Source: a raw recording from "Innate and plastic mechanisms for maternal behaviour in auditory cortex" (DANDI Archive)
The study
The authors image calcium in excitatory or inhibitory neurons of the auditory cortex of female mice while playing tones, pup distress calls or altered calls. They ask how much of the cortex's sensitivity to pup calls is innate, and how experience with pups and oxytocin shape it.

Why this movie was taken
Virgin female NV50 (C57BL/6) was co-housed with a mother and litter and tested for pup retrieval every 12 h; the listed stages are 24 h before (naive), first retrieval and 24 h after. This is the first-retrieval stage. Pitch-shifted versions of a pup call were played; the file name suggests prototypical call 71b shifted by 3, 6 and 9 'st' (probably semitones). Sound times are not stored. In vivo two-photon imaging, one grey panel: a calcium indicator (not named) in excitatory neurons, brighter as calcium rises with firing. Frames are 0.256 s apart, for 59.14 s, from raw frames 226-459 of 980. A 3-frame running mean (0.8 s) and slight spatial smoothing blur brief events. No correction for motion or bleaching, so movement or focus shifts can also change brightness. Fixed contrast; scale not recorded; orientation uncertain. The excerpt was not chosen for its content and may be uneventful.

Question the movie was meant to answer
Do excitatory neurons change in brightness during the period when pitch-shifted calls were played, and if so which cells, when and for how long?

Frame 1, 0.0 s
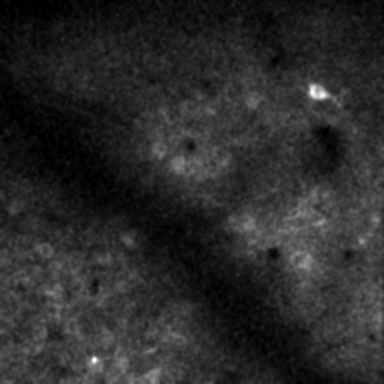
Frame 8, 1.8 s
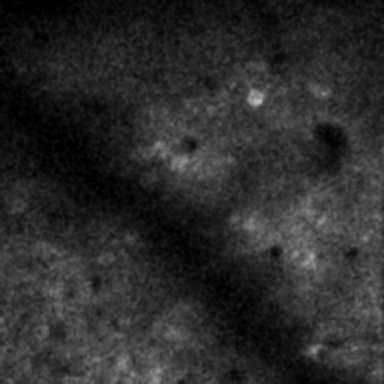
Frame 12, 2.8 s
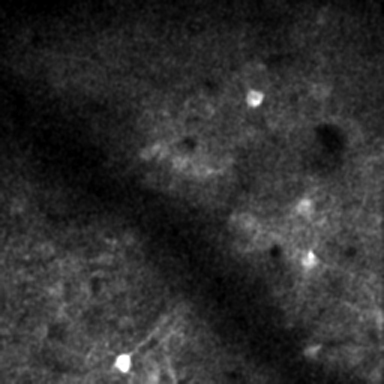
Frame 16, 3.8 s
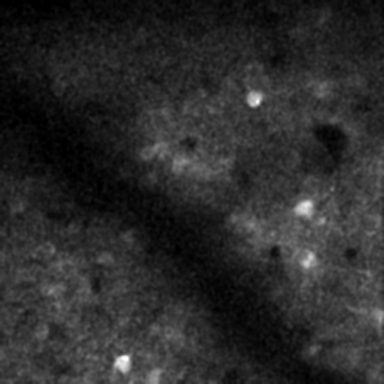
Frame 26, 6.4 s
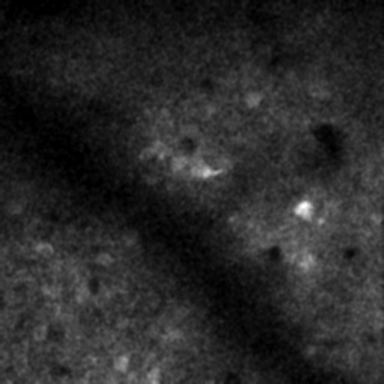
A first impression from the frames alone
Bout onsets in several cells fall close to a common interval of about 5.2 s. The noted onsets of the solitary-vessel neuron are 20.9, 26.2, 31.4 and 36.5 s, which gives intervals of 5.3, 5.2 and 5.1 s. Other events fall near the same grid: several structures at 10.4 s, the lower neuron at 26.0 s, the shadow-edge soma at 31.4 s, the beaded neurites at about 31.7, 36.9 and 42.2 s, the isolated neuron at 41.3, 46.6 and 57.2 s, and the upper neuron at 5.0 and 46.5 s. The summary said no regular rhythm is established, so this reopens that point. Sensory neurons can fire in step with a repeated stimulus, so a call repeated about every 5 s, answered on only some trials, would look like this; a slow intrinsic rhythm is the alternative. Several strong events lie off the grid (2.7, 18.0, 27.3, 39.8 s), and the grid was noticed after the fact, so chance is a real possibility.

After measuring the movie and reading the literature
A claimed five-second beat is not shared
One brain cell did brighten four times about five seconds apart, but the other cells in this clip do not follow a common beat better than chance, although another mouse's recording shows that activity can follow a 5.12-second cycle that is probably the sound schedule.

The sound cause cannot be tested here, because sound times are not stored and the source paper could not be opened. What can be tested is whether several auditory-cortex cells of this newly retrieving female share a beat of about 5.2 s. They do not, beyond chance.

One neuron does what the reader saw. The soma beside the solitary vessel rises at 20.74, 26.11, 31.49 and 36.35 s, and a beaded neurite patch joins it twice. A run this regular among eight structures has p=0.035 under uniform times, before allowing for the free choice of pattern.

The other cells do not share it. Across 24 structures and 47 onsets, R=0.16 at 5.12 s, p=0.39. Without the vessel neuron, 15 of 43 onsets fall in its preferred phase against 10.8 expected, p=0.20. Adding the reader's four off-grid events nearly halves its Rayleigh statistic. Some results lean the other way: 14 of 32 named onsets lie near the 5.2-s grid, those onsets have a corrected best period of 4.92 s (p=0.001) under a null that breaks co-firing, the population fold gives p=0.046, and vessel and bead traces give p=0.03-0.05 uncorrected. Locking of 30% of onsets would usually be missed (power 0.35).

The guess of a repeated sound is nonetheless sensible. In 1 of 5 other movies, NV43 with the same kind of call, background-subtracted cells lock at exactly 20 frames, 5.12 s (p<0.001). Two more show a weak preference in the same window, two none. Across six movies the whole-field signal is coherent at 20 frames on the raw-file clock but not on the clip clock, so averaging, excerpting or coding did not create it. Without NV43 this is marginal (p=0.02-0.13 by mask). That the cycle is the sound schedule is inferred.

In this clip the whole-field signal peaks at the phase predicted from NV43 (rank 1 of 20, p=0.001), but a simpler measure is weak (8 of 11 cycles, t=1.1), and dark pixels carry it: regressing them out leaves rank 4 of 20. Scattered fluorescence and a brightness change unrelated to activity both remain possible, so I do not call it neuropil activity.

The vessel neuron's rises fall 1.5-2 s after that peak, a phase favoured in 0 of 5 other movies. A late response is possible; chance is more likely. Call-evoked activity in co-housed virgins (PMC8387235) and offset responses (PMC13725235) are known, and nothing new is established.

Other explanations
1. Several cells truly driven by sound on some trials (about 0.2). For: NV43 cells lock to 20 frames; vessel and bead ROIs p=0.03-0.05 uncorrected; population fold p=0.046. Against: other named cells p=0.08-0.75; pooled onsets unlocked; vessel neuron's best period is 5.32 s; its four rises sit at raw phases 8-10, about 1.5-2 s after the whole-field rise, a phase favoured in 0 of 5 other movies.
2. Chance spacing in the vessel neuron (about 0.6). A 4-onset run this regular in any of 8 structures has p=0.035 (0.003 for this neuron alone) under uniform times; the correction does not cover all ROIs or the reader's free choice of pattern.
3. Intrinsic rhythm (about 0.03). No named neuron keeps a beat through the clip, and the pooled period is tied to raw-file frame number.
4. Motion or focus (about 0.03 for cell rises). In-plane motion has no evident cycle preference; axial motion is not measurable.
5. Whole-frame brightness change once per cycle, such as light leak or detector offset, rather than activity, for the main clip's whole-field signal (about 0.4, with out-of-focus fluorescence the alternative). Dark pixels carry it. It cannot explain single somata, nor the background-subtracted NV43 cells.
6. Processing. A 3-frame mean blurs onsets by about 0.25-0.5 s but has no 20-frame period; excerpt starts differ in phase (7, 15, 12, 18, 2, 1 mod 20) and the clip-clock test is negative. The 59-s excerpt holds about 11 cycles, which makes accidental four-event runs easier to find.

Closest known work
PMC8387235 (opened passages) is nearest: co-housed virgin mice, pup-call playback, auditory-cortex single units and GCaMP6s photometry aligned to playback. Same: call-evoked cortical responses around first retrieval. Differs: no two-photon single cells in the passages read, and no 5-s interval found there. Left as new: nothing established.
PMC13725235 (opened passages): offset responses throughout the mouse auditory pathway, two-photon included; relevant to a late phase, but different stimuli and a 1-s sound interval.
PMC13321355 (opened passages): brain-wide pup-call responses; no matching result in the passages read.
PMC8057817 (abstract only): OFF responses in two-photon mouse auditory cortex.
PMC2214813 (abstract only): sparse sound responses in unanaesthetised auditory cortex.

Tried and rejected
Tests the claim needs and that were run: period scan with per-cell shifts and shuffled intervals; epoch folding; named onsets, split-half phase, power simulation; raw-file phase with a window fixed from NV43; coherent spectrum, in-plane motion, dark pixels, single cells; co-firing-preserving null without the vessel neuron; raw-clock against clip-clock, five masks and dark-pixel regression. Checks supplied traces; checks stopped on script errors (11 after printing the main result repeated in 15).
Could not be run: sound-time alignment, the unprocessed 980 frames, deconvolution of unaveraged traces, axial motion, the paper's Methods.
Withdrawn after a check: my earlier description of the main clip's whole-field signal as a neuropil response. Rejected: a robust multi-cell beat, an intrinsic rhythm, in-plane motion, excerpting as the source of the cycle.

